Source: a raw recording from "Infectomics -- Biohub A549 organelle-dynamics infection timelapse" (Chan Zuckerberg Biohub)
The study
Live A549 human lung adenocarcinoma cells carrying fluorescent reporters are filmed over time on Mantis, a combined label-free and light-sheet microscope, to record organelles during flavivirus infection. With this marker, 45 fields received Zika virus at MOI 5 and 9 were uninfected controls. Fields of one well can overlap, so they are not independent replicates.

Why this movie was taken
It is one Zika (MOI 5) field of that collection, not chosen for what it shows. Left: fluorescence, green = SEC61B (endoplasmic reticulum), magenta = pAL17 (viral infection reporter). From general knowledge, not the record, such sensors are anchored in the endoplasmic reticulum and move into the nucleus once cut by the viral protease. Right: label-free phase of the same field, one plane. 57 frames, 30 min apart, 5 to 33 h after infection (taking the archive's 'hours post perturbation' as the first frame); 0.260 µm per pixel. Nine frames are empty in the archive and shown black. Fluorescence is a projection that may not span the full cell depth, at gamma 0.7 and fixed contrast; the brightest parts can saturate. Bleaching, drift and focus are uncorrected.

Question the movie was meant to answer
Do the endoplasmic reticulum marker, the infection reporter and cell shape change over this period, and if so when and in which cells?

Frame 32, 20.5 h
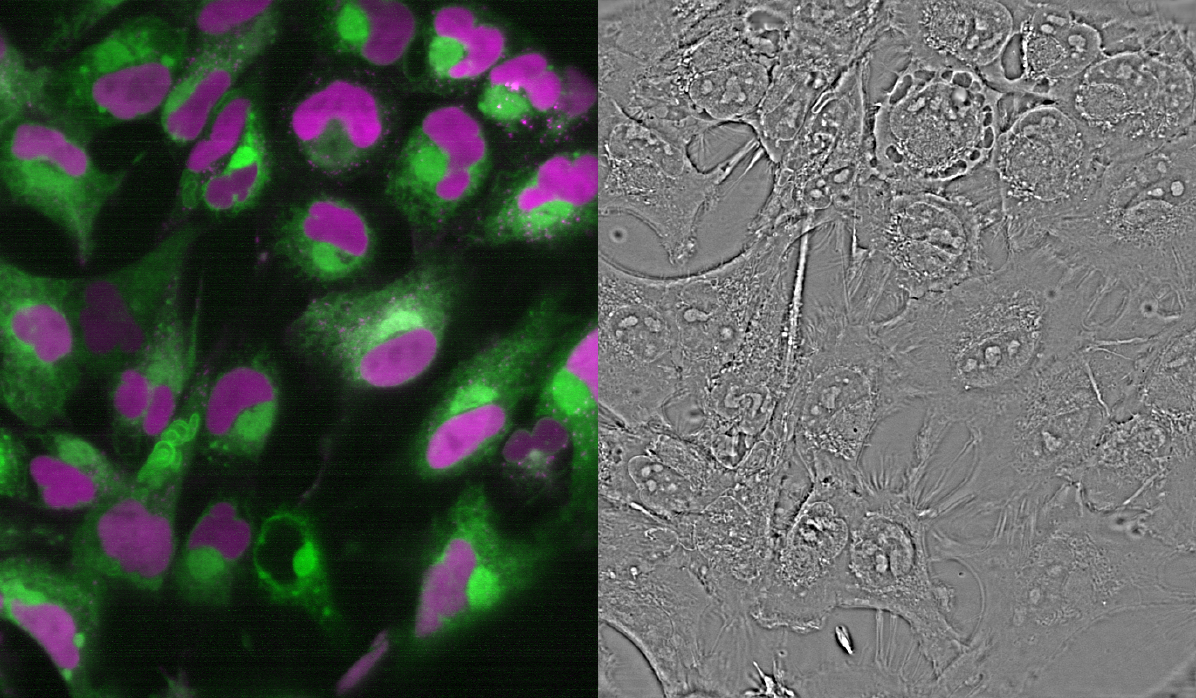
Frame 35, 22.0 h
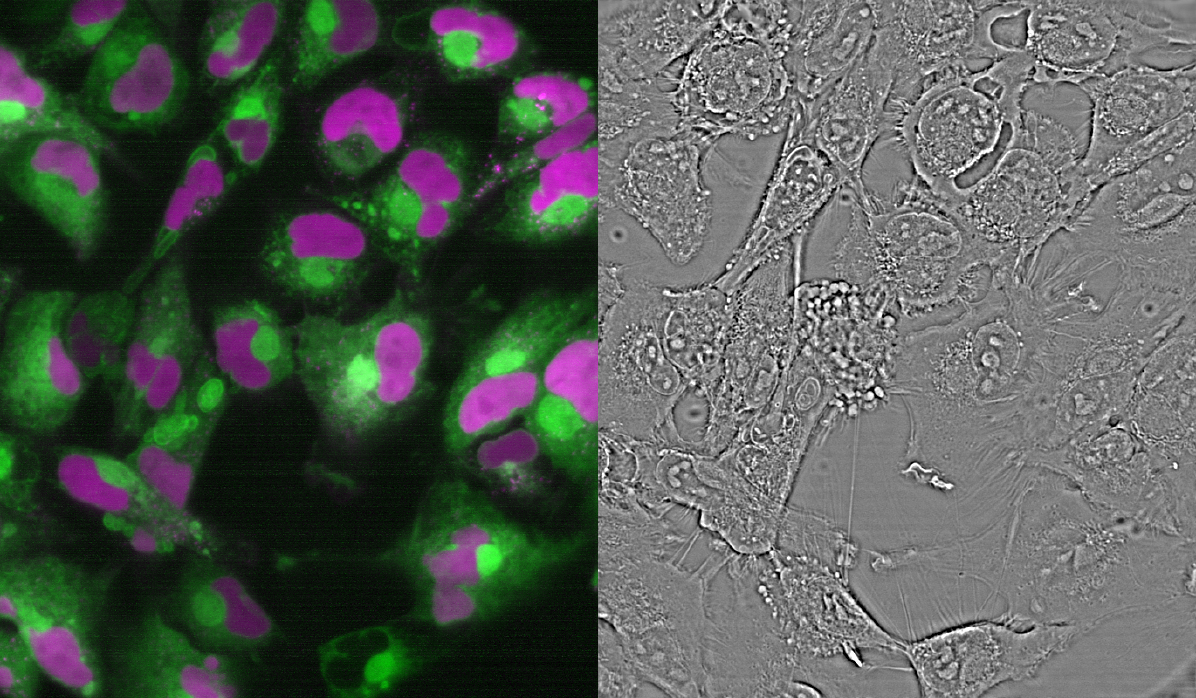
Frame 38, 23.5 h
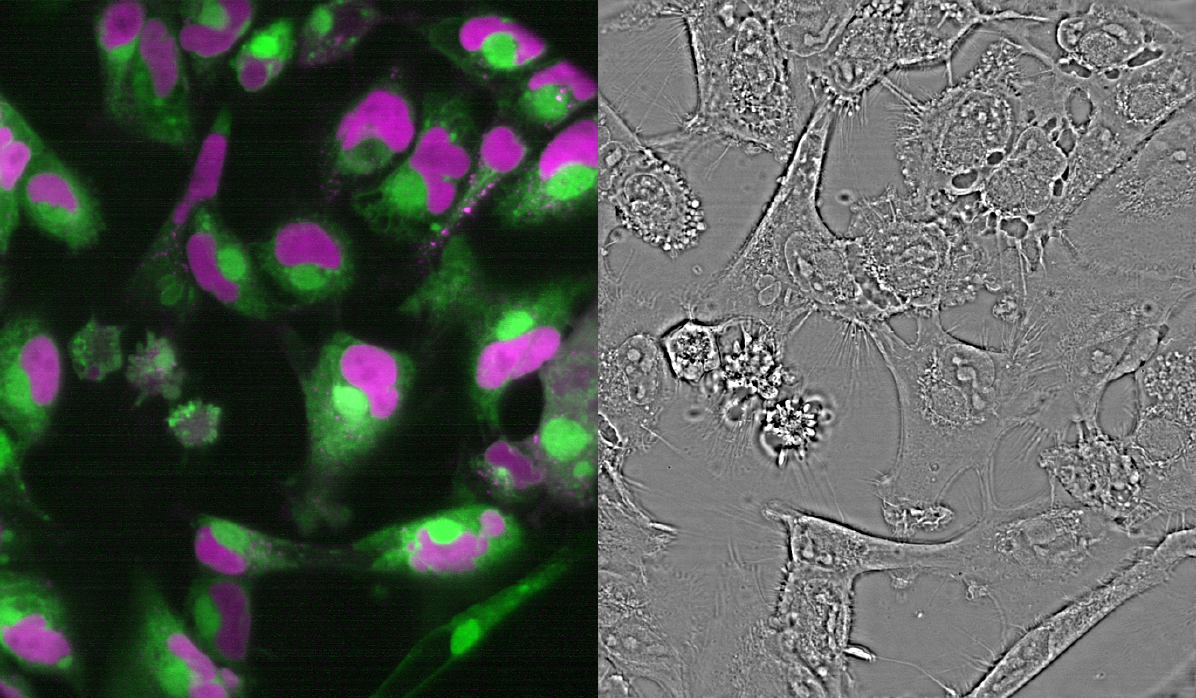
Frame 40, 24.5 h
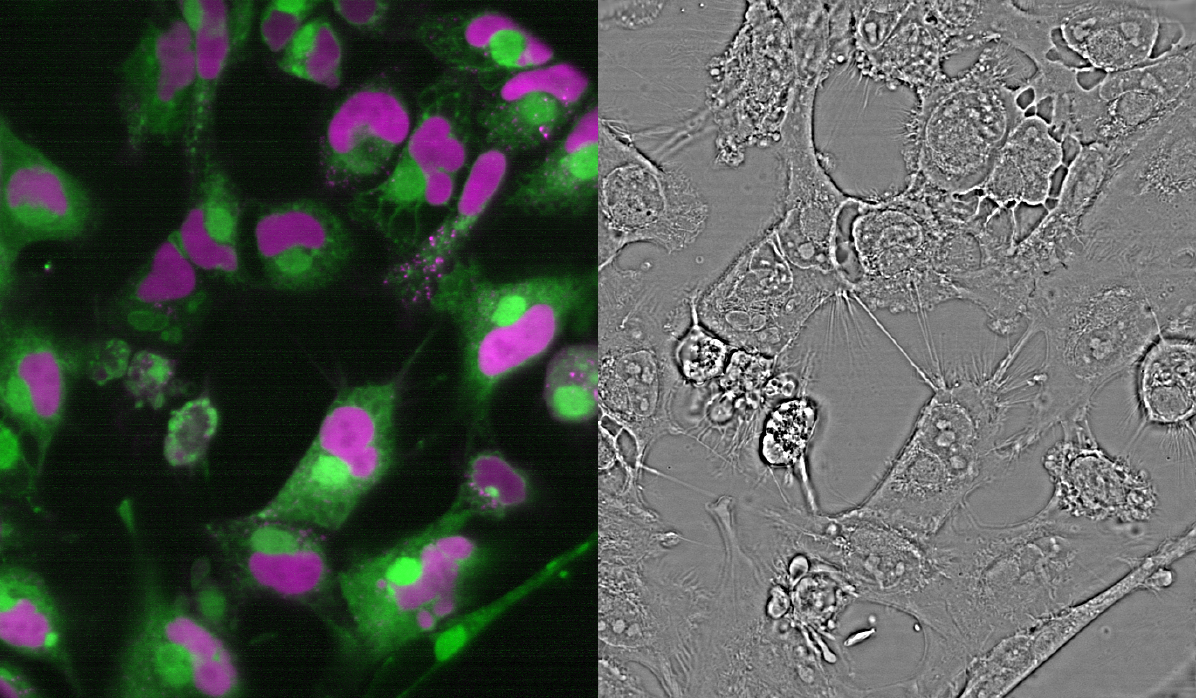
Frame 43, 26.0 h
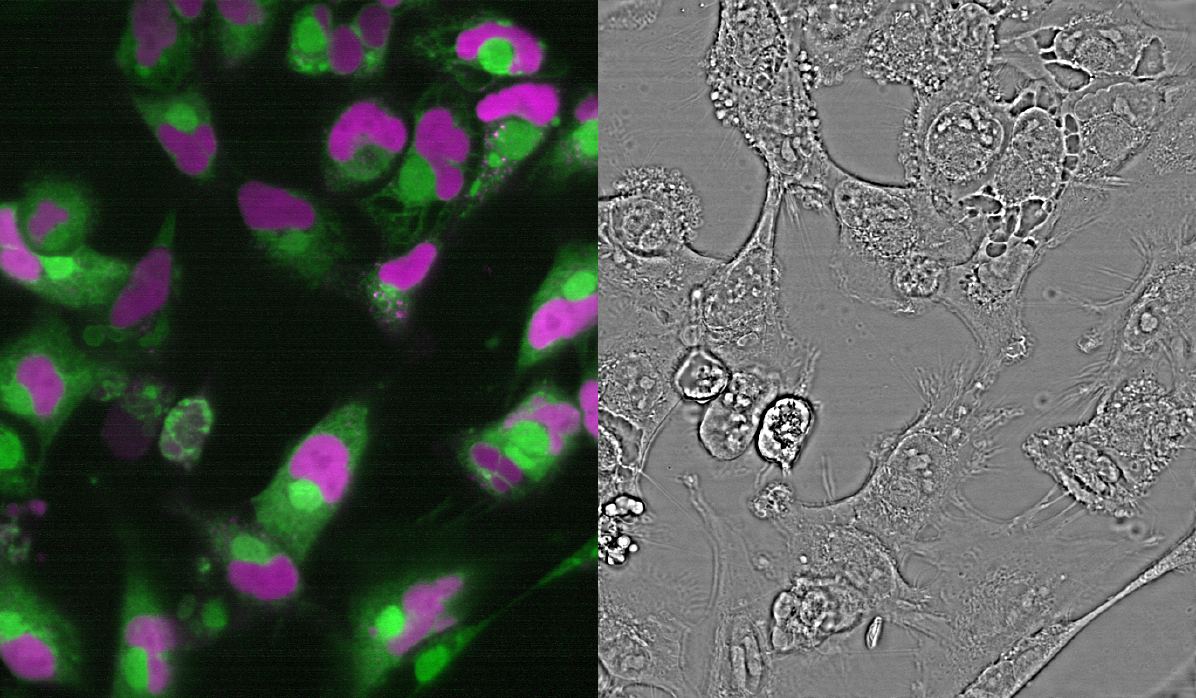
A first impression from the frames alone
A reporter-positive daughter that did not inherit the ER globule builds no visible new one in about ten hours. After division this small cell keeps bright nuclear pAL17 but has sparse SEC61B and scattered puncta, with no compact ER body in any displayed frame from 20 to 29.5 h. Its sister keeps a globule. The pale cell went from reporter shift to globule in about 4 h, so there was apparently time to rebuild. Inference: the body may be inherited as a unit and be hard to nucleate again in a cell with little ER, or this daughter may carry inherited cleaved reporter with little active replication. The notes report unequal inheritance but not the failure to rebuild.

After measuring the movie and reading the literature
One daughter kept the ER ball, one did not
In one dividing Zika-infected lung cell, the large ball of endoplasmic reticulum was seen before and after division and ended in one daughter; the other daughter had only a smaller cluster for about two hours and fell apart about ten hours after division, so a failure to rebuild the ball rests on one cell and its cause is untested.

What cannot be settled comes first. No stain shows whether this daughter replicates virus, its death ended the observation, and only one division of a large-globule cell was found. 'It cannot rebuild the body' is therefore untested.

What is seen, in 1 of 1 such division: an infected A549 cell at the upper right divides at 18.5-19.5 h, and its dense SEC61B globule, marked by magenta puncta, is present before and after and lies with the left daughter. In frame 29 it looks dimmer and less sharp, and integrity through mitosis was judged by eye at 30-min steps, so brief partial disassembly is possible.

The other daughter is followed from 20 to 30 h. Dense ER above a fixed level is 14-35 µm² at 24.5-29 h, against 64-123 µm² in its sister at 20.5-29 h. But it is not free of compact ER: at 24.5-26.5 h a perinuclear clump of about 15-33 µm² reaches the sister's brightness, then disperses. Contrast against surroundings was not lower than in the sister, and relative area overlaps hers late on; only absolute area separates them throughout. At 30.5 h the cell is fragmented and blebbed, so the first reader's last frame is a dying cell.

The other movies do not decide. In A3 a daughter's diffuse ER cap comes to look round over about five hours, but its measured peak and contrast fall, so growth is not shown. A second post-mitotic cell in the main movie brightens a small spot, which then partly fades. Two B3 daughters stay without a discrete globule through frame 45, and another B3 pair shows compact bodies about 6 h after division, from a mother without a mature globule. An uninfected field shows none at sampled frames.

Nuclear reporter rises for about 2.5 h and then stays flat; the sister's also rises. Re-import after mitosis and leaving the field edge explain this as well as protease activity.

Could the data processing produce it? The projection may miss depth, and a small or deep body in the daughter cannot be excluded, though a large one would have to stay hidden for about 20 frames in a moving cell. Gamma was undone, but saturation and reduced size limit intensity ratios. Blank frames do not fall at the division.

The nearest paper opened is PMC10754076: the sister fits its main compartments and the daughter's clump its smaller ones. What is left as new is inheritance by one daughter, once. Early death with aborted clustering is my preferred inference (about 45%), not a result.

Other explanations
1. Inherited cleaved reporter with little replication (about 25%). For: cleaved reporter spills at mitosis and is re-imported, so a bright nucleus is not evidence of replication; the level is flat after about 22.5 h. Against: only weakly, the ER clump at 24.5-26.5 h. Untested without stain.
2. Body inherited as a unit and hard to nucleate again (about 15%). For: this one cell. Against, by eye: in A3 a daughter of a mother without a compact body has a diffuse ER cap at 13.5 h that looks like a round body by 17.5-18.5 h. The numbers do NOT show growth there: peak falls 0.33-0.39 to 0.31 and contrast 9.2 to 4.7, so this is rounding-up of existing ER and only a weak counter-case. In the main movie a second post-mitotic cell's spot brightens 0.35 to 0.60 (17.5 to 23.5 h), then falls to 0.38-0.46 by 26.5-27.5 h at only about 7-16 µm², smaller than this daughter's clump; also weak.
3. Ordinary variation (about 15%). Two of two followed B3 daughters of a division at about frames 19-20 stay without a discrete globule through frame 45 by eye, but divided before reporter shift.
4. Body outside the projection: not excluded, see full report.
5. Bleaching or saturation: unlikely; sister and neighbours keep bright globules in the same frames.

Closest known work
PMC10754076 (opened, passages read) is nearest: Zika gathers ER into perinuclear main replication compartments of 50-300 µm² in HeLa; clusters under 50 µm² are smaller compartments; some infected cells have only those, and some none. Same: the sister's body (about 53-85 µm²) and the daughter's clump (about 15-33 µm²) fit these classes. Left as new: which daughter receives the body at a division (n = 1). Words for mitosis and daughter gave no hit in the passages returned; I did not read the whole paper.
PMC9640912 (opened, passages read): protease reporter moves to the nucleus from about 8 h of dengue infection and correlates with ER signal; no hit on daughters.
PMC7708840 (abstract only): Zika dense tubular ER matrices.
PMC13337110 (abstract opening only): symmetric ER inheritance in normal mitosis.
Five searches gave no paper on unequal inheritance of a flavivirus compartment; the search covers titles and abstracts only.

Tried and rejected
Automatic rings: took in neighbours' globules and merged nuclei; ring values discarded, only local nuclear medians kept. Watershed masks: cut off the daughter's cytoplasm and the sister's globule; discarded, so no total-ER claim. Hand-placed points replaced them, so point choice is mine and not blind. Montage scripts failed. Peak/annulus contrast did not separate daughter from sister. Rejected: rise in nuclear pAL17 as proof of active protease. Withdrawn from my first draft: that A3 shows a measured build-up and that the other movies refute a rebuilding failure; the numbers do not support either. B3 division at frames 42-44: mother had perinuclear bright ER but no mature round globule; compact bodies appear by eye by frames 55-57; context only.

